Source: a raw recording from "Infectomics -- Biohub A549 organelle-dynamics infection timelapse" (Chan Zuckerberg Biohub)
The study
Live A549 human lung adenocarcinoma cells carrying fluorescent organelle reporters are filmed in 3D on Mantis, a combined label-free and light-sheet microscope. The archive holds uninfected, Zika-infected and Dengue-infected cells, collected to follow organelle dynamics during infection. With this marker pair there are four uninfected fields (well B1) and four Dengue fields (MOI 5, well B2).

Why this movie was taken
It is one of the uninfected control fields; no virus or vehicle was added. Top panel: fluorescence, green = H2B (nucleus), magenta = CAAX (plasma membrane). Bottom panel: label-free phase of the same field, one plane. No channel reports infection. Scale 0.191 µm per pixel. 125 frames, 10 min apart, from 3 h to 23.67 h after the other wells of the plate were infected, taking the archive's 'hours post perturbation' as the first frame. Fluorescence is a projection that may not span the full cell depth, reduced in size, with gamma 0.7 and fixed contrast; the brightest parts can saturate. Bleaching, drift and focus are not corrected. Fields of one well may overlap, so they are not independent replicates. The recording was not chosen for what it shows and may be uneventful.

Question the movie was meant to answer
How do the nuclei, plasma membranes and overall shape of uninfected A549 cells behave over about 21 h, as a baseline for the Dengue-infected well?

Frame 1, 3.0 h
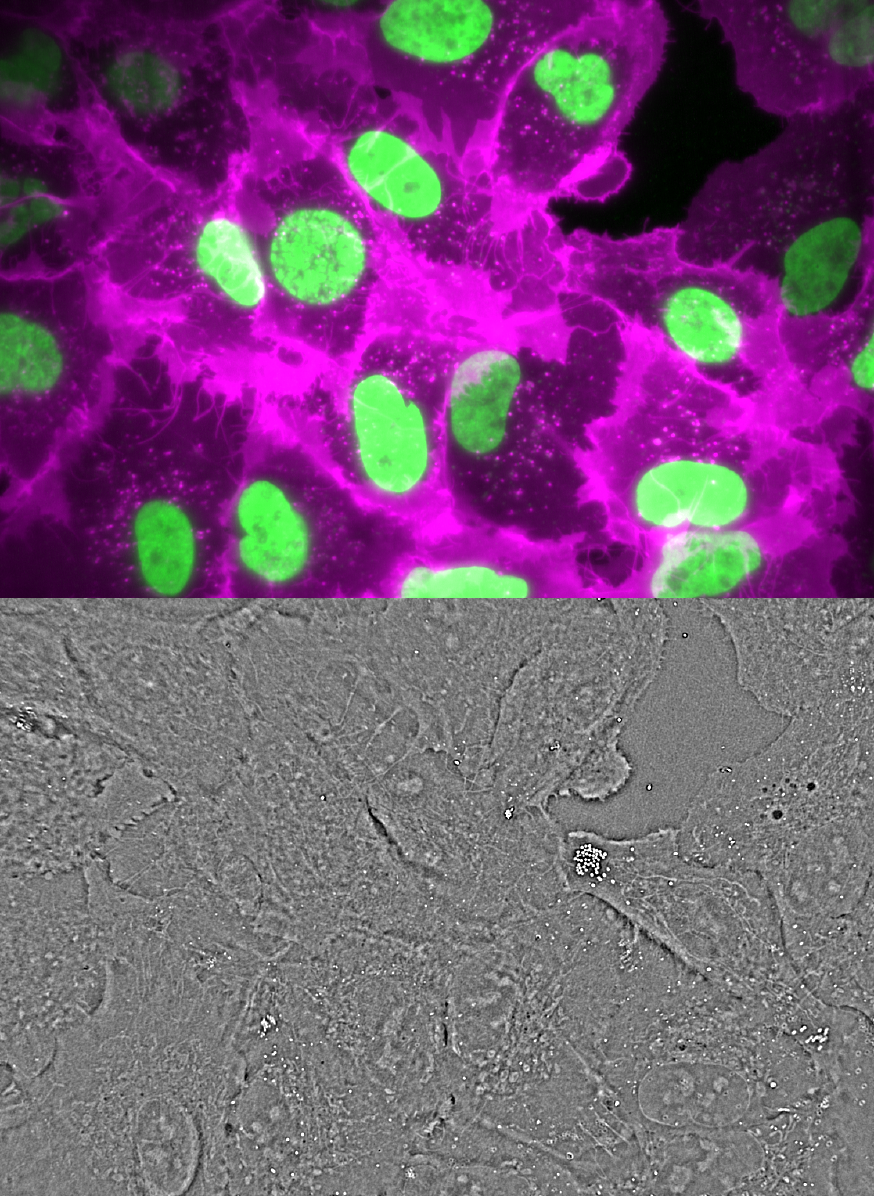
These are A549 cells, a lung adenocarcinoma line of alveolar epithelial origin, spread as a flat, nearly confluent sheet. H2B is built into nucleosomes, so its signal follows chromatin through condensation and division. The CAAX tag is lipid-modified and anchors in the inner leaflet of the plasma membrane, and some normally cycles through endosomes. The scattered cytoplasmic puncta here are probably that internal pool. With no virus added, the field shows how far nuclei and membranes change through growth, migration and division alone, the baseline for judging Dengue effects.

The cells now look adherent and mostly in interphase: nuclei are smooth ovals, and phase shows nucleoli in several. One large, round nucleus has coarse, granular chromatin, perhaps entering prophase; later frames can test this. Another is lobed, a common irregularity in cancer lines. Reporter levels vary from cell to cell, probably through unequal expression.

CAAX is strongest where neighbouring cells' thin margins appear to overlap, stacking membranes in the projection, and fine filopodia or retraction fibres cross these borders. Cells still border one open gap, and one extends a looped, ruffle-like protrusion into it. A cell at the gap's edge holds a cluster of refractile granules, possibly lipid droplets or lysosome-related bodies.

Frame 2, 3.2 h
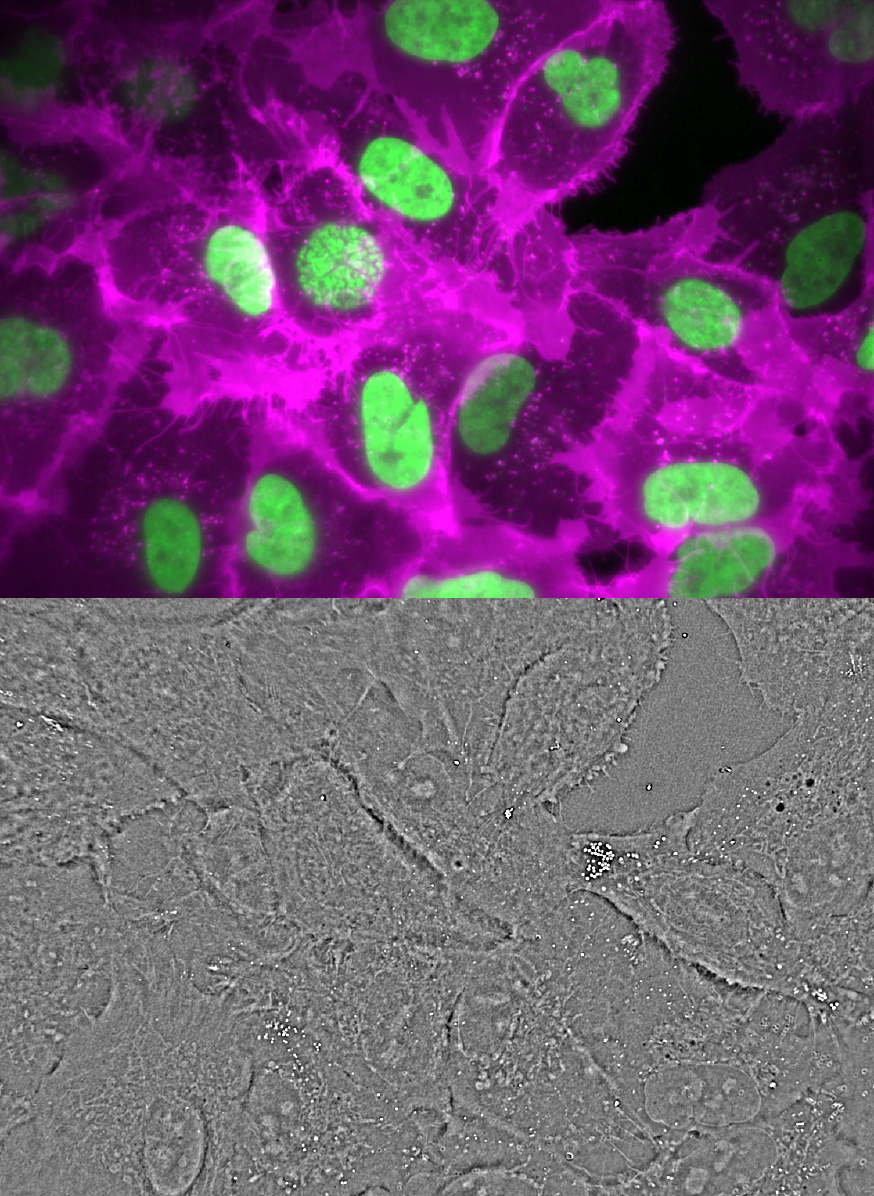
The cell with the round, granular nucleus is now in prophase, which supports the earlier suspicion. In ten minutes its H2B-labelled chromatin has gone from coarse grains to separate clumps and short threads, and the nucleus has shrunk by roughly 15% in area. In dividing cells generally, condensin and mitotic kinases drive this compaction. The chromatin still fills a smooth, round outline, so the nuclear envelope has probably not yet broken down. Phase shows a sharper, thicker margin around this cell, perhaps the start of adhesion loss and rounding, although a small focus change could add to it.

At the open gap, the looped ruffle has collapsed back, leaving an edge fringed with short spikes. This suggests rapid actin turnover, with little net advance into the space. A second, small gap has widened between cells near the paired nuclei, probably as their thin margins pulled apart. One interphase nucleus carries a deep cleft, probably a fold in its envelope; its H2B signal was too bright in the first frame to show the cleft, so it need not be new.

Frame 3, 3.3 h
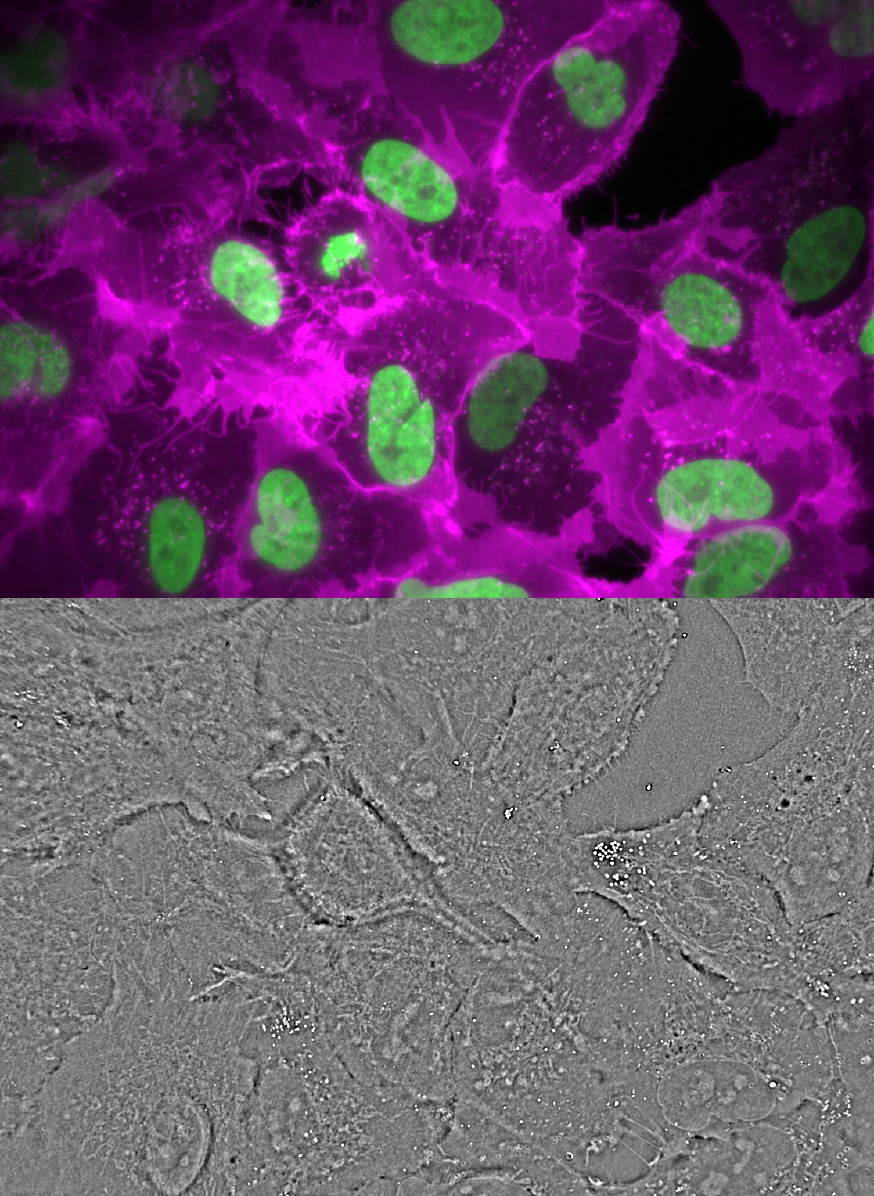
The prophase cell has passed into prometaphase. Its H2B-labelled chromatin has collapsed from a round nucleus full of threads into one small, bright, jagged mass, so the nuclear envelope must have broken down within these ten minutes. Spindle microtubules are probably capturing the chromosomes and drawing them together. The ragged outline suggests they are not yet fully aligned on a metaphase plate.

The cell body is rounding at the same time. In phase it has drawn into a compact, thick-edged polygon, still tethered by a long tail. CAAX shows fine membrane strands radiating from it, probably retraction fibres left at former adhesions, and bare substrate has opened on one side. In mitotic cells generally, adhesion disassembly, cortical actomyosin tension and osmotic pressure drive this rounding.

A second cell, cut by the left edge of the field, may be following: its lobed nucleus has turned finely granular, as in prophase. A dim nucleus above the first cell is evenly labelled, with CAAX puncta lying over it, so it is probably in interphase. The other interphase nuclei keep their shapes, including the deeply cleft one.

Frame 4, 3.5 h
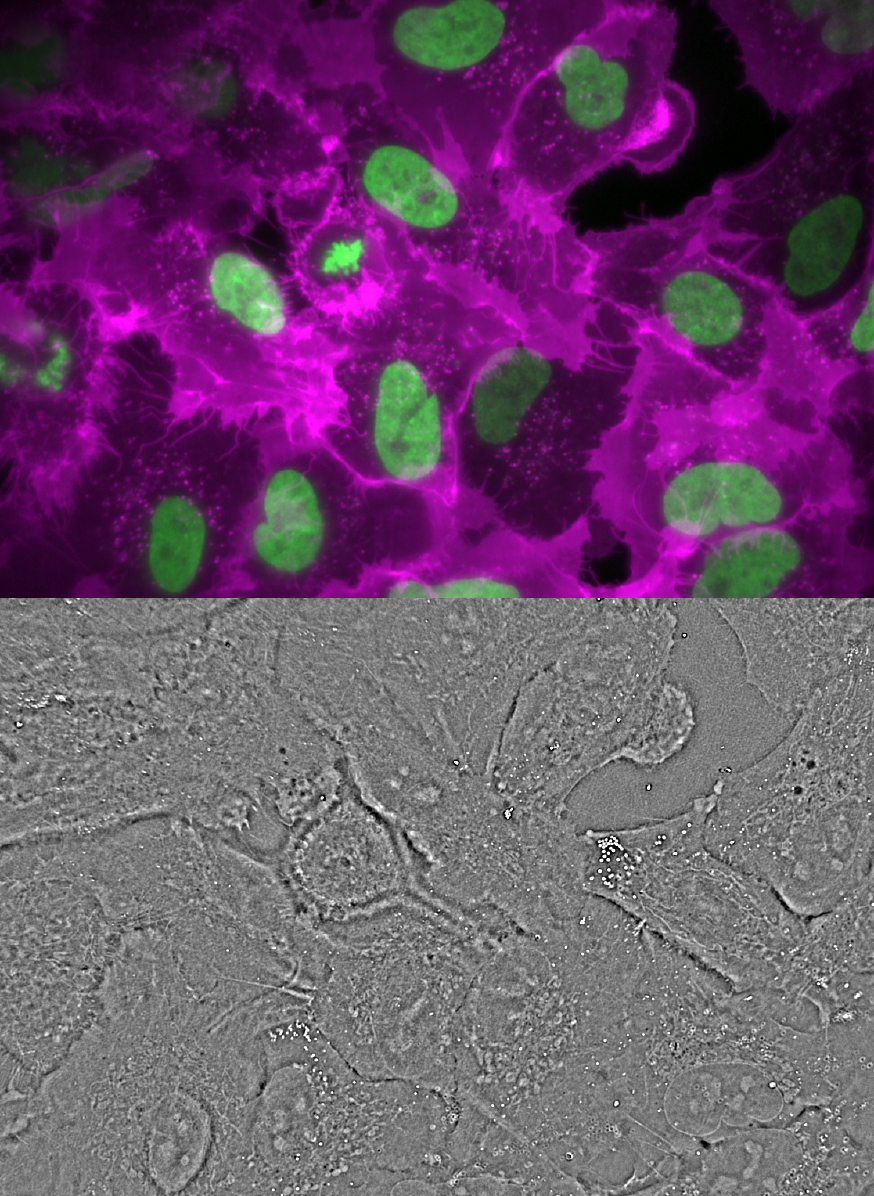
The mitotic cell is still in prometaphase. Its H2B-labelled chromatin stays one compact mass, but chromosome arms now project from its edges and no clean metaphase plate has formed, so chromosomes are probably still being captured and aligned. The cell body keeps rounding, with a more circular, thick-edged outline in phase. CAAX is concentrated along one flank, probably where retracting membrane stacks against neighbours. Ruffled membrane now partly covers the bare substrate beside it, probably pushed out by a neighbour.

A second cell, at the left edge of the field, has moved on in mitosis. Its lobed nucleus, already granular ten minutes ago, has become separate bright chromatin clumps with no clear nuclear outline, suggesting late prophase or early prometaphase. Its margin in phase is pulling in, and spiky CAAX-labelled fibres surround it.

At the open gap, the cell with the lobed nucleus has pushed out a broad, rounded lamellipodium with a CAAX-bright ruffle, probably by a local burst of actin assembly. The small gap near the paired nuclei has narrowed. The dim nucleus above the first mitotic cell remains smooth and uncondensed.

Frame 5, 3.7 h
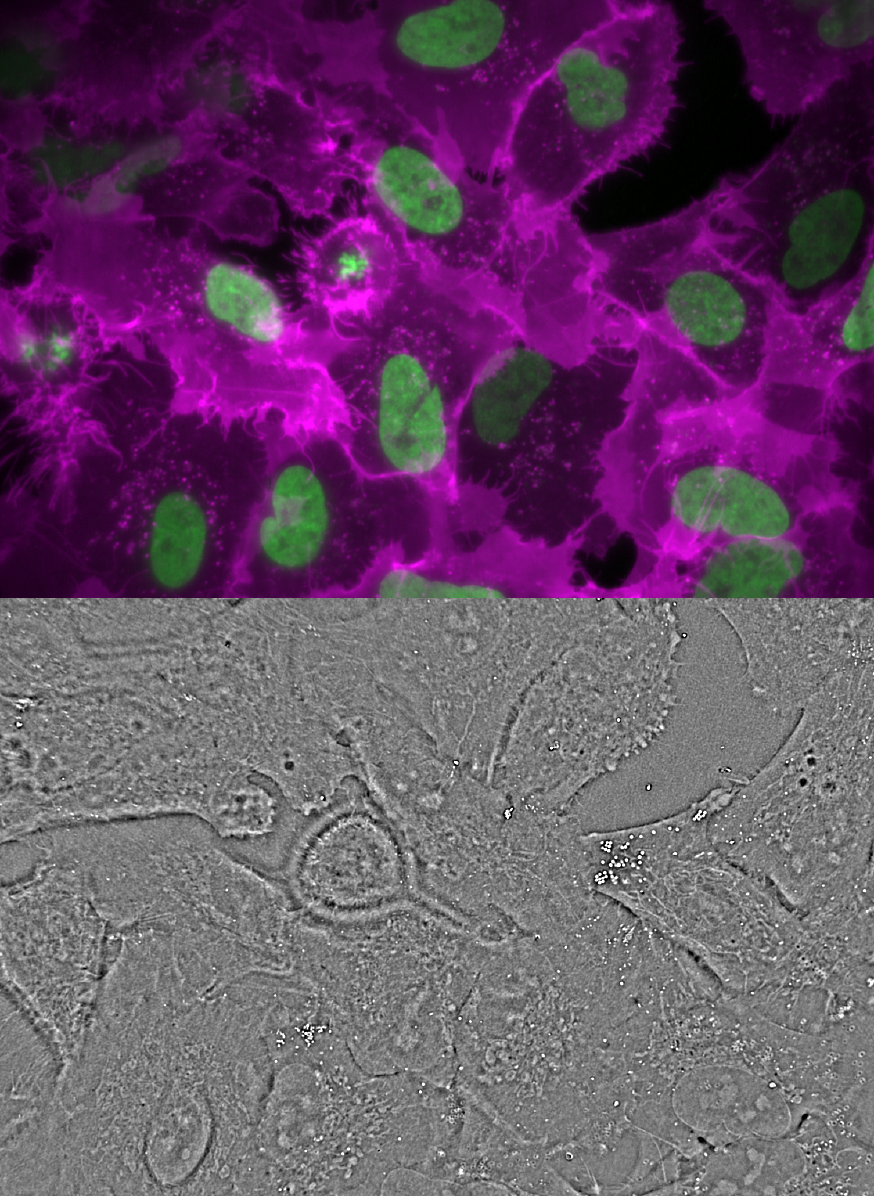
Both mitotic cells are still rounding, and neither has reached a clear metaphase plate. In the first, H2B-labelled chromatin remains a small, jagged mass. It looks smaller and blurrier, perhaps because the chromosomes are turning or rising from the focal plane as the cell gets taller, so this need not mean further compaction. Phase shows a smoother, rounder body with a thick margin, and CAAX marks a spiky fringe of probable retraction fibres, which in mitotic cells generally keep the body tethered.

The second cell is probably now in prometaphase: its chromatin has drawn into two smaller, fuzzy clumps without a nuclear outline. Its body has pulled into a narrow polygon, leaving dense CAAX-labelled fibres where it had spread.

The ruffle beside the first cell has withdrawn, leaving a smooth lobe and a larger bare gap. At the open gap, the broad lamellipodium has also collapsed to a short-spiked edge, a second protrusion and retraction without lasting advance.

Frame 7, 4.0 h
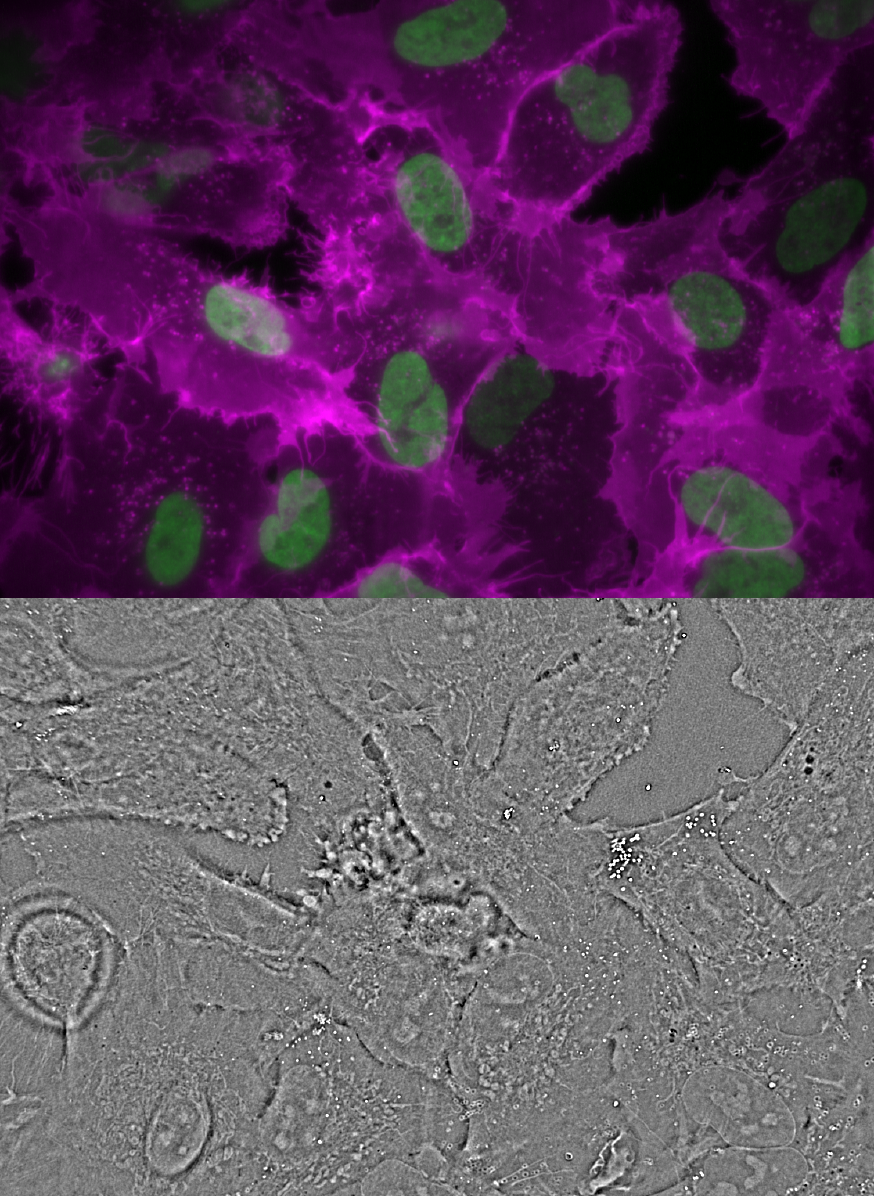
The first mitotic cell has probably gone through anaphase and begun cytokinesis. It was still one round body with a single compact chromatin mass at 3.8 h. Ten minutes later phase shows two irregular, blebbing bodies side by side, as expected when cortical actomyosin contracts during division. The H2B evidence is incomplete: only a faint blur lies over one body, and the other shows CAAX-rich spikes without clear chromatin. The chromosomes may lie outside the projected depth. Blebbing death is a less likely alternative; two re-forming nuclei would exclude it.

The second mitotic cell has finished rounding into a thick-edged sphere on a thin tether. Its two chromatin clumps now appear as one small, dim mass, probably chromosomes gathering as the cell rises above the imaged layer.

Beside the dividing cell, a neighbour's rounded lobe has spread into a broad, ruffled front. The small gap near the paired nuclei is now covered by membrane, probably from advancing lamellipodia.

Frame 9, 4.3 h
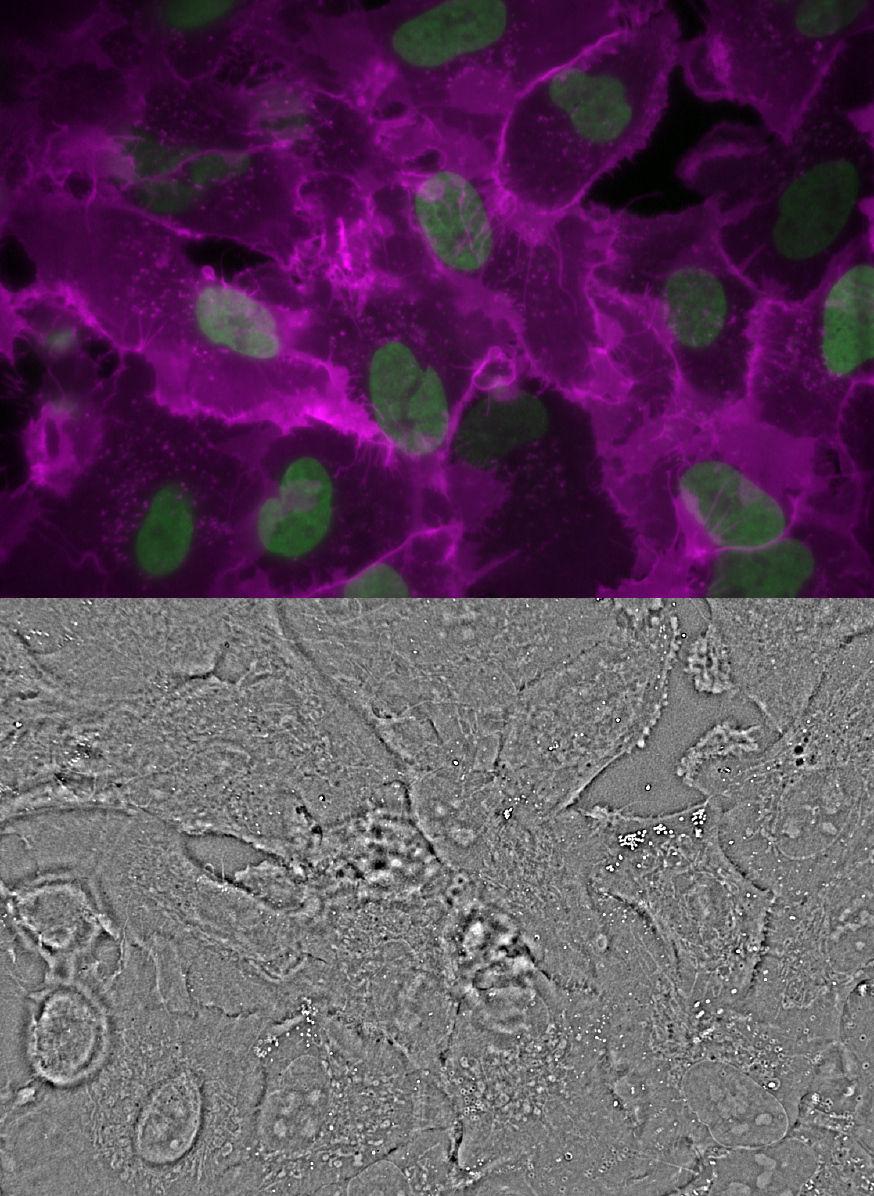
The second mitotic cell, at the left edge, has divided. It was one sphere at 4.0 h; by 4.2 h a furrow had pinched it into two blebbing lobes, and now two smoother bodies are joined by a narrow neck. H2B shows two faint masses, one per body, so the chromosomes have probably segregated, though most of the chromatin may lie outside the imaged depth. In animal cells generally, a RhoA-driven actomyosin ring makes this cut, leaving a midbody bridge. CAAX surrounds the lower daughter, with fibres still anchoring the pair.

The first pair's bodies have moved farther apart and remain rough, probably as the daughters start to respread. This favours division over blebbing death, but two re-formed nuclei are still not visible.

At the open gap, two cells on the far side have pushed in thick, CAAX-rich ruffles, mostly in the last ten minutes, and narrowed it. The bare patch beside the first pair has also shrunk as neighbours advanced. Whether these gains last is unclear, since earlier protrusions collapsed.

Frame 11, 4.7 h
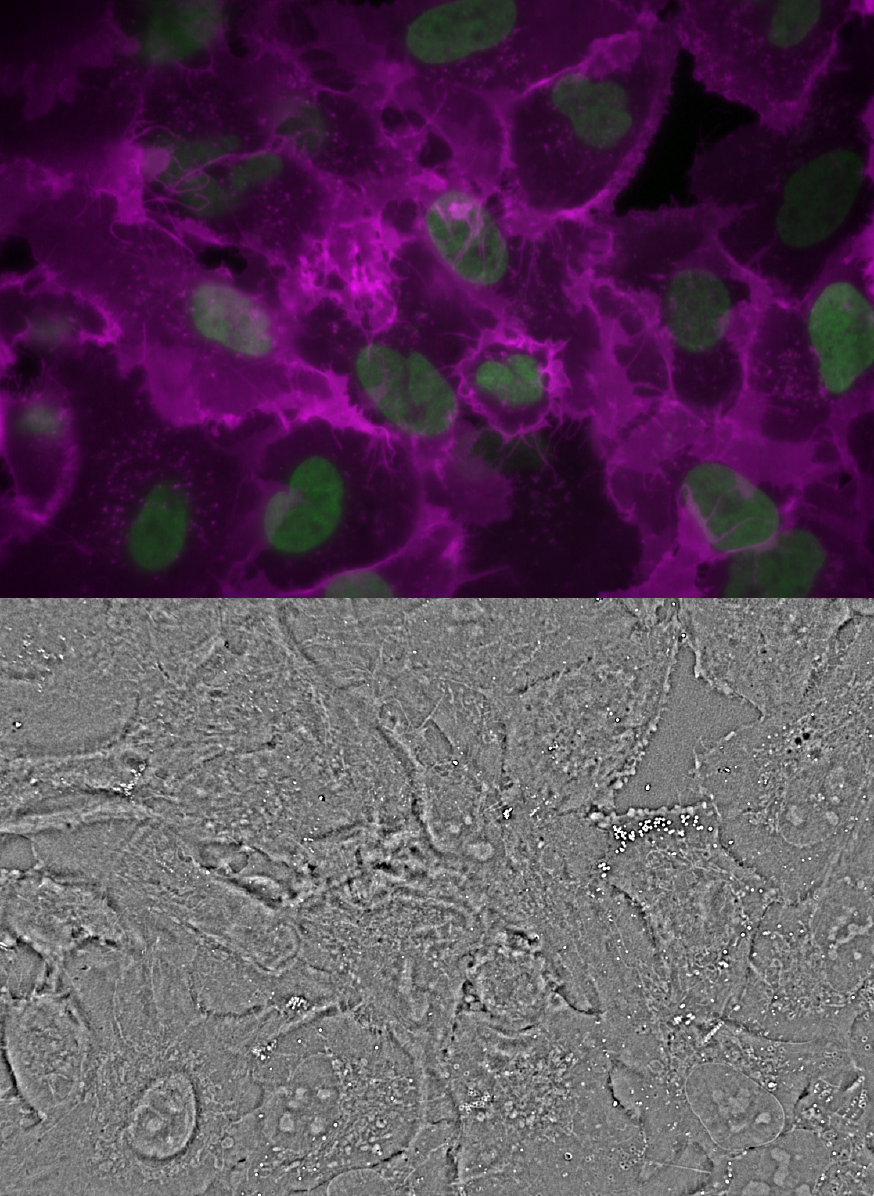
The first mitotic cell has clearly left mitosis. At least one daughter is rebuilding an interphase nucleus: by 4.5 h H2B marks a small, rounded nucleus within a CAAX ring, and ten minutes later this is larger, smoother and slightly lobed. This fits chromatin decondensing inside a re-formed envelope and importing protein. The spiky CAAX fringe has widened and phase blebbing has eased, so the daughter is probably re-adhering and spreading. This argues strongly against blebbing death, although the sister remains a tangle of CAAX-rich folds without a clear nucleus.

The second pair is also flattening. The upper daughter has lost its round outline and extends a ruffled margin, while the lower has lengthened. Their faint, blurred H2B masses now lie farther apart, probably still largely outside the imaged depth.

At the open gap, the thick ruffles on the far side have thinned into flat lamellae and the space has narrowed further, so this advance has held. The bare patch beside the first pair has nearly closed.

